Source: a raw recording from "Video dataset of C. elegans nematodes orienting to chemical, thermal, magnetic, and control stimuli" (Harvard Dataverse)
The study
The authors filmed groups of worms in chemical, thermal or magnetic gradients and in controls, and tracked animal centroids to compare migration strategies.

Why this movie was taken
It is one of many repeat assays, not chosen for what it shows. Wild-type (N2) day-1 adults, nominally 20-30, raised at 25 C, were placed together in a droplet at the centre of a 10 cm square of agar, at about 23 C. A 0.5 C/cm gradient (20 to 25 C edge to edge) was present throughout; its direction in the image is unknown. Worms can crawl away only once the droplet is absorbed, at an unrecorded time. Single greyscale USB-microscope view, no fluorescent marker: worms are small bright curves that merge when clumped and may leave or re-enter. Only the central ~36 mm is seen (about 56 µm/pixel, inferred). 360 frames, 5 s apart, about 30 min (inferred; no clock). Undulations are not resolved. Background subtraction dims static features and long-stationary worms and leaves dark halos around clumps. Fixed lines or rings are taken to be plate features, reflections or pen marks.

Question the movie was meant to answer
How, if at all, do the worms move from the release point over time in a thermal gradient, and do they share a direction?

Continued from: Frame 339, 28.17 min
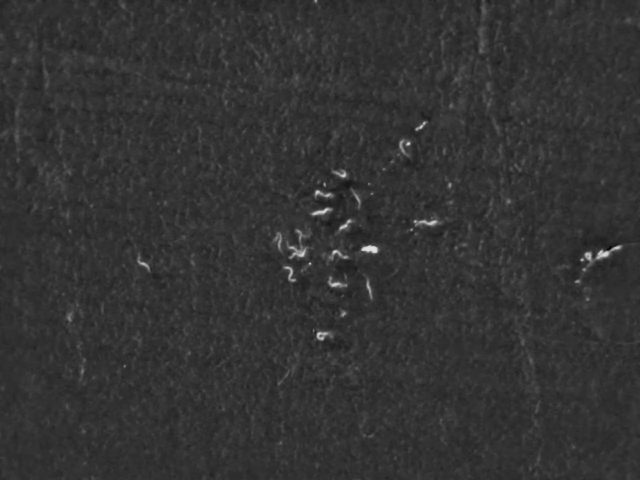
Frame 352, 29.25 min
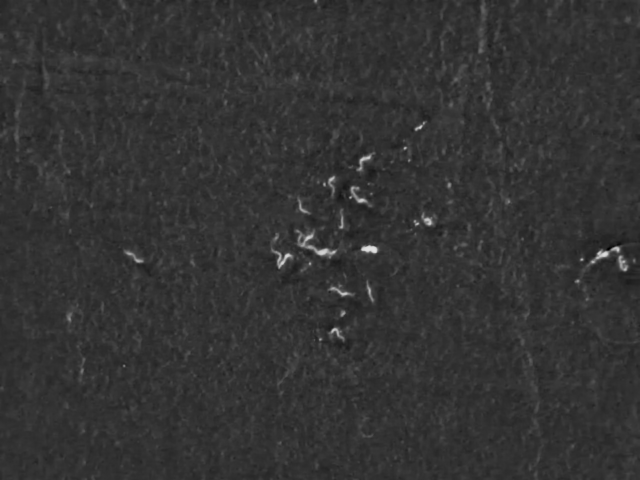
Worms near the release point briefly share a body axis but do not convert it into shared travel. At 28.50–28.67 min several lie roughly parallel yet gain little ground. Around 28.92 min many are compact or hooked, including the upper trail-making worm and widely separated animals, and by 29.25 min their axes diverge. About half of the separable bodies are then compact, where one in six is usual, so this second cluster is stronger than the one at 24.25 min. The plate does not visibly shift, so a shared jolt remains a guess, and touch among neighbours or chance could also gather turns in time. Tracking along an isotherm would need sustained travel, which is absent.

The trail-making worm lingers until 28.92 min, then runs inward about 2.3 mm in 20 s (roughly 115 µm/s), so its slow search did not reflect lost propulsive capacity. The worm beyond the ring does the reverse, changing from extended to coiled nearly in place. The outermost worm beside the clump coils, edges inward, hooks and ends slightly outward.

A central worm coils, then joins neighbours in a chain, showing that contacts can still form late. The thin straight body beside the ring has now stopped sliding.

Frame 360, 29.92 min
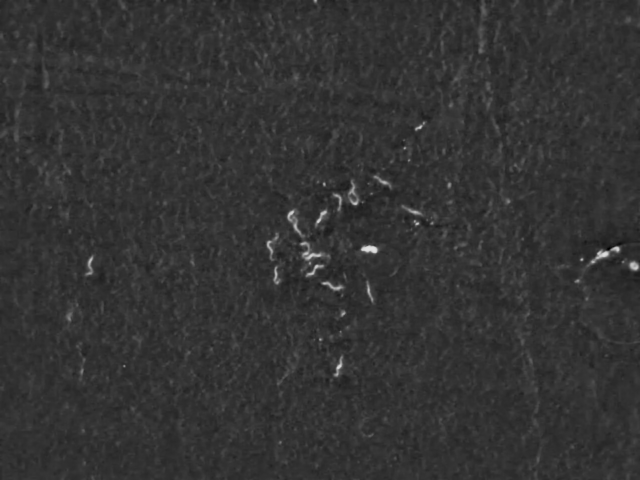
Two worms convert search into outward travel, but on different axes, so the movie closes without a shared thermotactic heading. The lower worm straightens and crawls outward about 1.8 mm at roughly 45 µm/s. The outermost worm beside the clump runs outward some 2 mm, then by 29.84 min swings its axis sharply, as a deep turn would. On the opposite side the worm by the outer arc, about 18 mm from release, is compact at the edge of view. The worm beyond the ring uncoils and crawls inward about 0.9 mm, while the trail-making worm hooks, re-coils and leaves sideways. Below the centre, another loops tightly near 29.59 min and reopens almost in place, so bending without progress persists.

The central chain breaks into separate worms by 29.67 min, and a few touch again without massing. About 15 moving worms remain visible, most within a few millimetres (roughly 0.2–0.3 °C) of release. Persistent turning probably keeps them there, though weak drive toward 25 °C could be hidden. Fewer worms are visible than the nominal 20–30, so animals that left the view could have been biased unseen.

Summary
*C. elegans* crawls by body-wall muscle waves, while head sensory neurons and interneurons adjust how often runs give way to reversals and deep turns. In other work, AFD supplies the temperature signal; no neural activity was recorded here. At 0.00 min, most worms were clumped and a few had already left. One ran outward at about 160–180 µm/s and left the view by 0.83 min, while another returned to the group. From 4.58 to about 21 min the clump repeatedly loosened and re-formed, probably through contact, capillary attraction in residual liquid, or both. It broke up from 21.34 min, and bodies were mostly separate by 24.00 min. Even so, dispersal stayed slow: worms coiled, hooked, reversed course and returned, as in the local search that follows removal from food. One worm that lay still for minutes between the clump and a ring on the plate crawled off from about 23.2 min, so its quiescence was reversible; the bright shape on that ring is a plate feature. Late runs were short and on different axes. At 29.92 min about 15 moving worms were visible, most within several millimetres of release, with two outliers about 13 and 18 mm away on opposite sides.

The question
The movie answers this partly. It shows how the worms moved: slow, uneven spreading by short runs, frequent reorientation and returns, first limited by clumping (0.00, 12.08 min) and later persisting without it (24.00–29.92 min). I saw no lasting shared direction. Dispersed worms had mixed axes at 21.92, 25.25 and 29.92 min, and the one partial alignment, near 25.84 min, was gone by 26.84 min. Whether the gradient influenced them is not answered: the warm side is unknown, worms left the view, and heads and short turns are unresolved. In two no-stimulus recordings of the same dataset, clumps also lasted at least 15 min with worms lingering near release, so lingering does not need a gradient. In other work, worms below their cultivation temperature can move without thermal bias (PMC1450292). A weak bias could be hidden, so absence of thermotaxis is not shown.

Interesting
1. *Turning persists after the clump opens.* Worms stayed in search for most of 30 min, longer than the roughly 15 min often reported for local search (PMC4358340), although only about half of individual worms may show a clear switch (PMC12310198). Contact, late release or a weak thermal cue might prolong it. Confidence is high for persistence, low for cause. Test single worms with timed release, with and without the gradient.

2. *Coils outlast an omega turn, and sometimes cluster.* Some bodies stayed compact for 15 s to over a minute (18.00–18.84, 25.84–26.42 min), and near 28.9 min about half were compact together. Repeated turns, pauses or surface-film drag could explain the long coils. A shared jolt is unsupported: the plate did not visibly shift then, and the one 0.2 mm jump, at 16.75 min, drew no burst of folding. Confidence is moderate. Film at 10 or more frames per second, tapping wetter and drier agar at known times.

3. *Spots appear along paths and fade* (19.0–19.9, 22.5–30 min). Spacing of about 0.5–0.8 mm, near one body wave, and loss of contrast over less than a minute to several minutes favour dents in the agar or its water film over eggs. The mark left where one worm lingered (27.50 min) did not fade, so it may differ. Confidence is moderate to high for the fading trails, low for that mark. Inspect the agar under higher magnification for eggs and later hatching, and compare egg-laying-defective mutants.

